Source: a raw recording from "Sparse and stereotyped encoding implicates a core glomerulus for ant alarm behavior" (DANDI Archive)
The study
The authors image odour-evoked calcium in the antennal lobe, the brain's first smell centre, of living clonal raider ants (Ooceraea biroi). They ask how alarm pheromones are represented across glomeruli, and how alike this is between individuals.

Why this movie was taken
It is one of many recordings with alarm pheromones, general odorants or paraffin oil (negative control), not chosen for what it shows. Here a 60-day-old worker (line B; ie1-DsRed, ObirOrco-QF2, 15xQUAS-GCaMP6s) gets the general odorant ethylpyrazine (48%) from 2.3 to 7.3 s. GCaMP6s in olfactory sensory neuron axons brightens as calcium rises. Right lobe; up is lateral, right anterior, but the picture may be rotated or mirrored. Left panel: fluorescence, dim planes brightened. Right panel: rise over the first two volumes, largest among planes; falls are not shown. Two-photon, 40 volumes at 0.83 per second, 0 to 47.18 s; 0.385 µm pixels. Maximum projection of 8 of 33 planes (15 µm apart, 35-140 µm deep), so depth is lost and activity between planes can be missed. Sideways movement was corrected; depth drift and bleaching were not. Movement can cause speckle, patches or bright edges at right. Contrast is set per movie.

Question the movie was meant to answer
Does calcium in the antennal lobe change around the odour pulse, and if so where, when and for how long?

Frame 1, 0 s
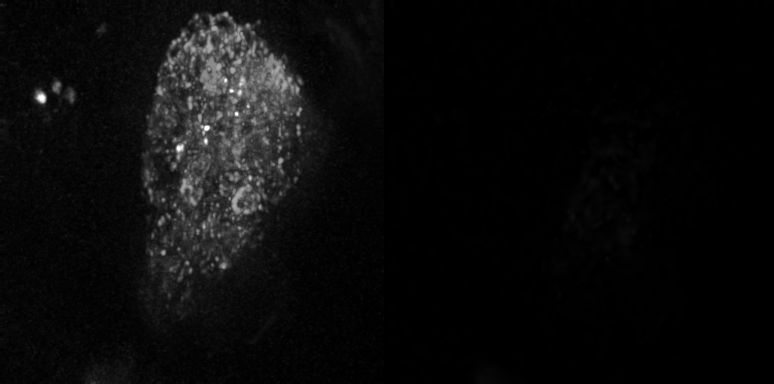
The antennal lobe is at rest, before odour arrives, and its olfactory sensory neuron axons hold only baseline calcium. These neurons sit in the antenna, where odorant receptors paired with the co-receptor Orco form ligand-gated cation channels. An odorant that fits opens them, and spikes run down the antennal nerve to the lobe. In insects generally, axons sharing a receptor converge on the same glomerulus, so an odour's identity becomes a pattern of active glomeruli; this ant has roughly 500. Calcium entering the axon terminals triggers transmitter release onto projection neurons and local interneurons, which are unlabelled here. GCaMP6s therefore reports the input to the lobe, and its slow decay will outlast the calcium itself.

Resting GCaMP6s outlines the whole lobe as a densely speckled axonal neuropil, with a few rounded, rimmed profiles that are probably single glomeruli. The brightest points, in and beside the lobe, could be indicator-rich varicosities, aggregates or autofluorescence; brightness alone does not mean activity. The change map is almost empty, as it must be, since this volume helps define the baseline.

Ethylpyrazine, starting at 2.3 s, will test whether a general odorant recruits few or many glomeruli, and for how long.

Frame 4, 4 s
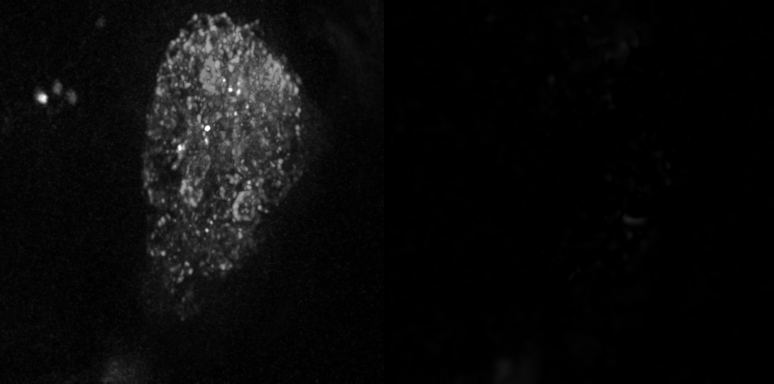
About a second into the pulse, the antennal lobe shows no broad odour response: most sensory axons stay near baseline calcium, with the same speckled neuropil as before. The clearest rise is a thin crescent along the medial margin of the large rimmed profile, probably a glomerulus, in the lobe's medial half. It was absent just before odour onset, but tissue movement explains it better than calcium entry: the profile's rim now reaches about 2 µm further medially, and the crescent lies exactly on that new border. A small depth shift that cuts the glomerulus at another level would do this.

Calcium entering axon terminals in the glomerular shell remains possible, but it should brighten the rim in place. Faint specks elsewhere in the lobe are no more convincing, and the glow beyond it preceded the odour.

Odour delivery, receptor activation and GCaMP6s's rise all take time. In similar recordings from this species, responses were not usually seen in the first five volumes (PMC11265976), so the quiet lobe does not yet exclude a response. Persistence and filling of the glomerulus would favour calcium.

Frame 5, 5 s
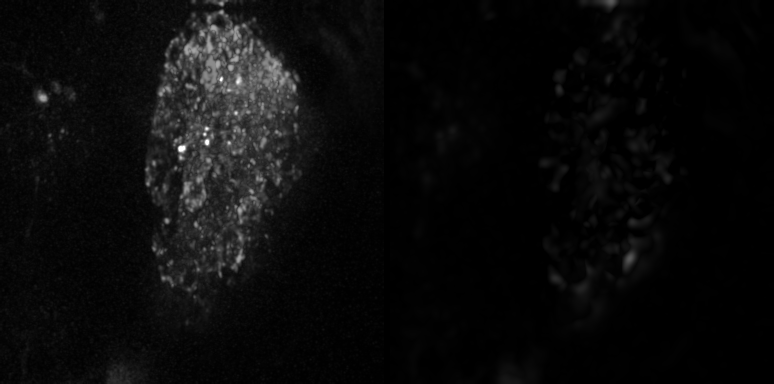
The lobe has moved within the head, so this volume samples different slices of the sensory axon neuropil; that displacement, rather than odour-driven calcium, best explains most of the change. The large rimmed glomerulus-like profile has lost its smooth rim and left a beaded ring. Another curved border has appeared medial to it, and some bright points have vanished as others emerged. Axonal texture also appears outside the lobe, where little was visible before. Calcium would brighten terminals in place, not replace their anatomy.

The change map agrees: rises are scattered patches across the whole lobe, strongest along its anteromedial margin and at the lateral edge of the field, with no clearly filled glomerulus. A crescent like the earlier one remains beside the rimmed profile, but it has shifted along with the changed anatomy and has not spread inward, which weakens the case for calcium there.

The ant may have moved in reaction to ethylpyrazine, but spontaneous muscle contraction or gut pumping could do the same. A modest glomerular response could be hidden beneath this shift.

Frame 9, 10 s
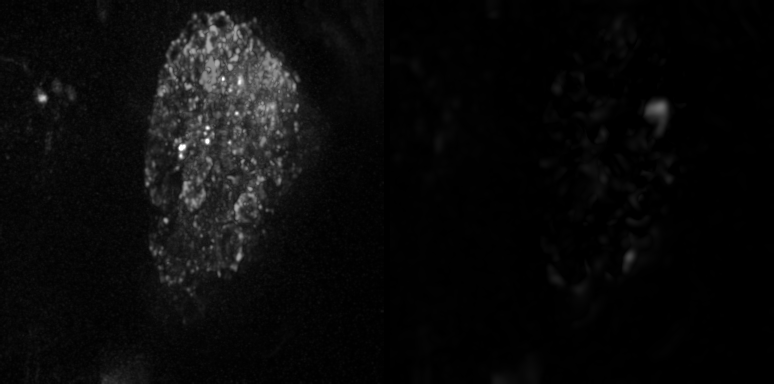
The antennal lobe now shows its first convincing candidate odour response: sensory axons in what is probably one glomerulus, or two neighbours, gain calcium at the anterior margin of the lateral half. A faint spot appears at 6 s, grows in place by 7 s, is unmistakable by 8 s and is still climbing at 10 s. It fills a compact, rounded patch with a short tail pointing medially, and the fluorescence brightens at the same place.

Tissue movement explains this poorly. The lobe held still between 6 and 7 s while the patch grew, and by 10 s the scattered patches elsewhere were fading while this one strengthened. A smaller shift from 7 to 10 s partly restores the large rimmed profile, so the lobe is probably moving back toward its original depth.

The rise begins before the odour ends at 7.3 s, so it is not an offset response. A delay of about 4 s after valve opening is not unusually late: in similar recordings from this species, responses were not typically detected in the first five volumes (PMC11265976). The earlier shift may also have hidden the true beginning. So far, input looks sparse in the sampled planes.

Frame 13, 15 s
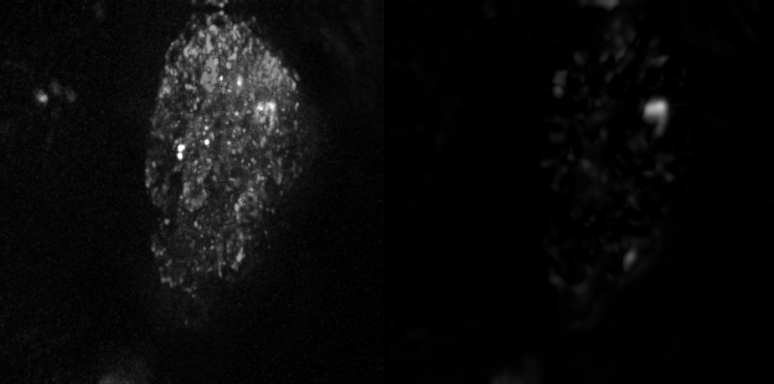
Sensory axons in the one convincing patch, at the lobe's anterolateral margin, are still gaining calcium at 15 s, over 7 s after the odour ended. The mean rise has almost doubled since 10 s, pausing only briefly at 11 to 12 s, while the patch keeps the same compact shape and medial tail and the terminals within it brighten in place. GCaMP6s decay alone should make the signal fall by now, so calcium is probably still entering faster than it is cleared. Ethylpyrazine lingering on the antenna, plausible at 48%, or slow receptor deactivation could sustain firing.

Two small adjoining spots at the lobe's posterolateral margin strengthen by 11 s and hold. They could be weak input to other glomeruli, but they first appeared with the 5 s displacement, scattered patches return alongside them and anatomy shifts again at the lateral tip, so depth drift is more likely. The partial return toward the original depth seen by 10 s has therefore reversed. Drift may also inflate the main patch, though its stable shape and continued growth favour calcium.

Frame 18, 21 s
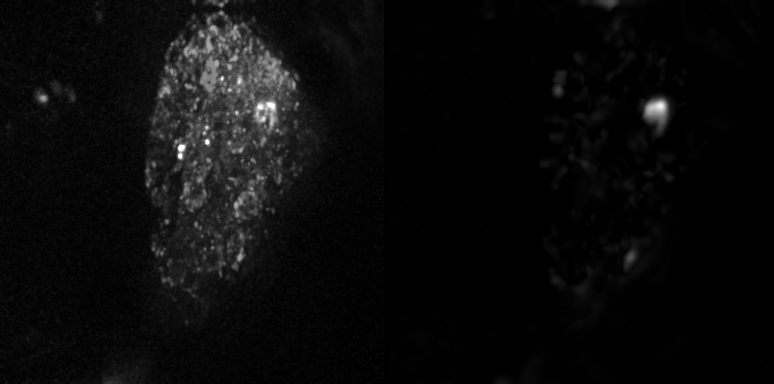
The sensory axons of the responding region still hold high calcium at 21 s, over 13 s after ethylpyrazine ended, with no decay and a further gain of about a quarter since 15 s. The patch keeps its shape and position while its terminals brighten. They now resolve as a small ring around a dimmer centre, with a separate arm on the anterior side that joins it laterally and gives the patch its medial tail. A ring fits axons ending in a glomerular shell, as in most honeybee glomeruli (PMC3807565), but the arm could belong either to the same glomerulus or to an adjoining one.

GCaMP6s alone should not keep brightening this long, so the axons are probably still firing, perhaps because odorant lingers around the receptors. A lasting depth offset that placed brighter terminals in the plane could add to the signal, but it would not by itself produce steady growth while the anatomy around it holds still.

The posterolateral spots and the anteromedial patch also hold, without growing comparably. Surrounding anatomy is almost steady, so their persistence probably reflects the earlier displacement. Any broader response remains undetected in these planes.

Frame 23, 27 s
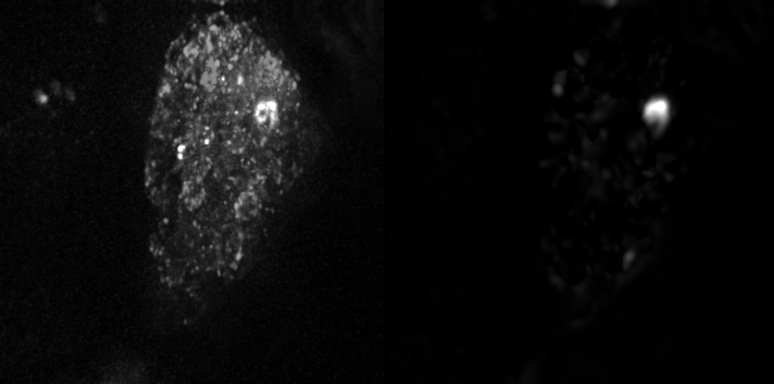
The responding region shows no recovery at 27 s, over 19 s after ethylpyrazine ended: calcium in its sensory axons has climbed by roughly another third since 21 s, with the largest single step at about 22 s. The brightest terminals, where the ring meets its anterior arm, now reach the top of the display range, so the real gain there is underestimated. Ring and arm both intensify and stay distinct, open medially between them, so one glomerulus with axons in its shell and two neighbours remain equally possible.

The change stays selective. The posterolateral spots merely hold and the anteromedial patch weakens slightly. Small rises at the lateral tip around 23 to 25 s have mostly gone by 27 s, and faint texture returns in the tissue posterior to the lobe in the last volume, so both look like slight movement rather than new input. The main patch climbs through this without a matching jump.

Continued firing, perhaps from odorant retained around the receptors, remains the likeliest cause. However, a climb this long after the pulse is unusual, and gradual depth drift into brighter terminals, or odour-independent activity, could contribute.

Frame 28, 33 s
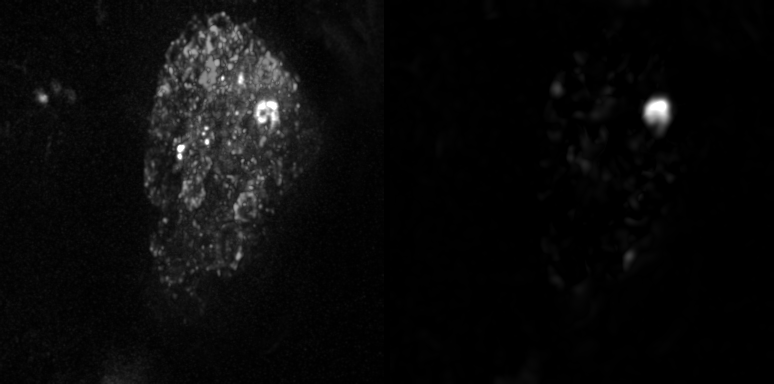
The responding region still has not recovered at 33 s, over 25 s after ethylpyrazine ended: its sensory axons hold their calcium signal, dipping slightly at 28 to 29 s and then regaining it with a small further increase. The rise is levelling off into a plateau, and no second onset appears. The brightest terminals are at the display limit, but the dimmer margins of the patch show the same levelling.

Meanwhile the more lateral of the posterolateral spots fades, flickering, while its neighbour mostly holds, and the scattered rises across the lobe thin out. Those changes therefore look more like displacement partly relaxing than sustained input. Because the main patch does not fade with them, a shared depth shift explains it less well, although local drift remains possible.

The bright terminals still form a small ring with a separate arm on its anterior side, open medially, so one glomerulus or two adjoining ones remain possible. Persistent firing, probably from retained odorant, still fits best, but sustained calcium in the axons without matching spikes cannot be excluded: in fly olfactory neurons, axonal calcium stays high during a long odour stimulus even though firing at the antenna adapts (PMC6581506).

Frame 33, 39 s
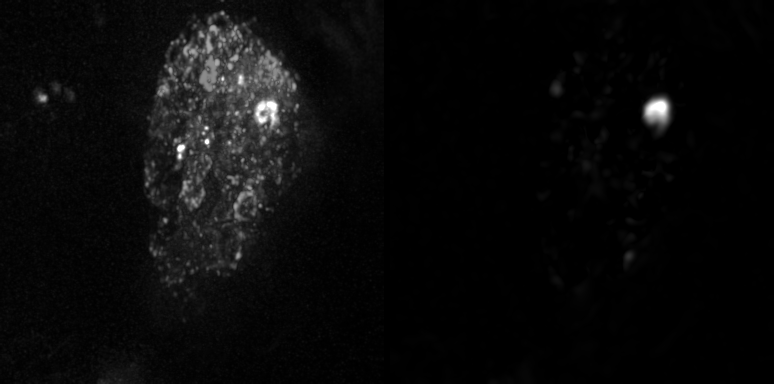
The sensory axons of the responding region hold their calcium plateau through 39 s, over 31 s after ethylpyrazine ended, with no clear decay, further climb or new onset. The small ring and its anterior arm keep their shape and brightness, and the active area neither spreads nor recruits neighbours.

Elsewhere, the anteromedial patch loses over a third of its signal and the scattered rises continue to thin, while the inner posterolateral spot declines more slowly. The neuropil around them keeps its arrangement, so these are probably remnants of the earlier displacement slowly relaxing, and the main patch again does not follow them.

A stable plateau means that calcium entry and removal are roughly balanced in these terminals, if depth is steady. Retained odorant driving continued firing remains plausible, but so flat a signal without washout fits equally well with receptor neurons locked into sustained activity or slow calcium clearance. GCaMP6s cannot separate these, and a local depth offset could still contribute.

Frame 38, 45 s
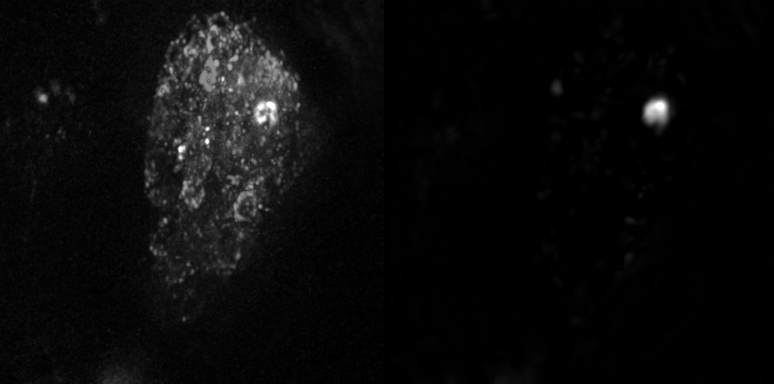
The sensory axons of the responding region keep most of their calcium at 45 s, almost 38 s after ethylpyrazine ended, but the signal stepped down at 40 s and has since stayed about an eighth below its 31 to 39 s level. That is more than the usual flicker between volumes, and could be the first hint of recovery, bleaching or a small local displacement. The small ring and its anterior arm still fill the same patch, and no neighbouring glomerulus has joined.

From 44 s the brain shifts slightly in depth: faint specks appear in the tissue posterior to the lobe, as they did more strongly in the 5 s displacement, and the thin crescent beside the large rimmed profile is visible again, as at 4 s, which confirms that it tracks depth rather than odour. The anteromedial patch flickers with this and is weak by 45 s, which also fits movement. The main patch dips by only about 8% at 44 s and regains it, so it depends little on depth, which favours real calcium there.

With the recording nearly over, the sampled planes support one sparse and unusually long-lasting input that began during the pulse. One trial cannot show that ethylpyrazine caused it, but a second ethylpyrazine recording from this ant lights up the matching site with a similar long course, and an ethanol recording does not, so ethylpyrazine is the likely cause.

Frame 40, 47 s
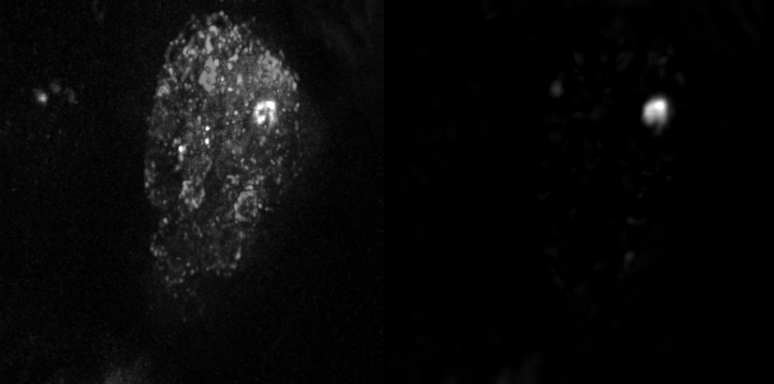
The sensory axons of the responding region end the recording with calcium still high, almost 40 s after ethylpyrazine stopped. The same patch remains filled at about five sixths of its peak, so most of its decay was never captured and about 40 s since its onset is only a minimum duration.

The lobe shifts slightly again in the last volume: faint scattered rises return across its lateral half, while fine axonal texture changes around them. The ring and anterior arm also look a little less distinct, so this site is not wholly insulated from movement. Its overall intensity nevertheless holds, which still favours calcium over displacement alone.

Across the movie, calcium probably rose in one glomerulus, or two neighbours, beginning at about 6 to 7 s while the odour was still on, climbing until about 33 s and staying up. Retained odorant driving continued firing would explain this; slow calcium clearance or a local depth offset remain possible, while odour-independent activity is less likely because the matching site responds again in another ethylpyrazine recording from this ant. Other glomeruli may have responded between planes or beneath the early movement.

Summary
Olfactory sensory neurons carry odour information from the antenna to the antennal lobe. In insects generally, axons sharing a receptor meet in one glomerulus, where calcium entry releases transmitter. GCaMP6s reports that calcium, and so the lobe's input.

At 0 s the axons were at baseline. At 4 s, during the ethylpyrazine pulse, no broad response had appeared. By 5 s the lobe had shifted, probably in depth, and the scattered rises across it mostly reflected changed anatomy. From about 6 to 7 s, while odour was still on, and clearly by 8 s, axons at the anterior margin of the lobe's lateral half gained calcium in one compact patch about 11 µm across, probably one glomerulus or two neighbours. The signal climbed steadily, reaching half its maximum at about 15 s and its peak at about 33 s, when its centre had risen by more than 500%. It held to 39 s, then stayed about an eighth lower to 47 s. It did not spread, and most of its decay was not captured. Weaker patches elsewhere followed tissue movement more than the odour.

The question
Mostly answered for this site. Calcium very probably rose in sensory axons at one anterolateral site, from about 6 to 7 s and still high at 47 s, so it lasted at least about 40 s. The frames at 0, 10, 21, 33 and 47 s show this best: the patch is absent at 0 s, clear at 10 s, and much stronger in the same place from 21 s on. Growth in place while rises elsewhere faded favours calcium over movement. The 5 s shift could hide the true onset or brief responses, and the gaps between planes could hide other glomeruli. A second ethylpyrazine recording from the same ant shows the matching site responding during the pulse and staying high, with a weaker neighbour not seen here, while an ethanol recording from this ant shows no such response. Ethylpyrazine is therefore the likely cause, although no paraffin oil trial was compared.

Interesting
1. The responding axons kept calcium high for almost 40 s after the pulse, and it kept climbing for about 25 s of that. Retained odorant, receptors slow to close, self-sustained firing or slow calcium clearance could explain this. In flies, olfactory axon calcium stays high during a long odour stimulus while antennal firing adapts (PMC6581506), so calcium need not mirror spikes. I am sure of the persistence, which recurs in the second recording, but unsure of its cause. Longer recordings with antennal spike recordings, lower concentrations and measured odour washout would separate these.

2. The active terminals formed a small ring around a dimmer centre with a separate anterior arm, visible from about 11 s. Sensory axons may end in the glomerulus's shell, leaving its core to other neurons, as in most honeybee glomeruli (PMC3807565). Confidence is moderate, because two adjoining glomeruli remain possible. Dense depth stacks with labelled projection neurons would test it.

3. The lobe shifted about 2 s into the pulse and did not fully return. The ant may have reacted to the odour, but spontaneous muscle contraction is at least as likely, because the second ethylpyrazine recording from this ant shows no such abrupt shift at that time. Confidence in a link is low. Filming mouthparts and body across repeated odour and paraffin oil trials would test it.

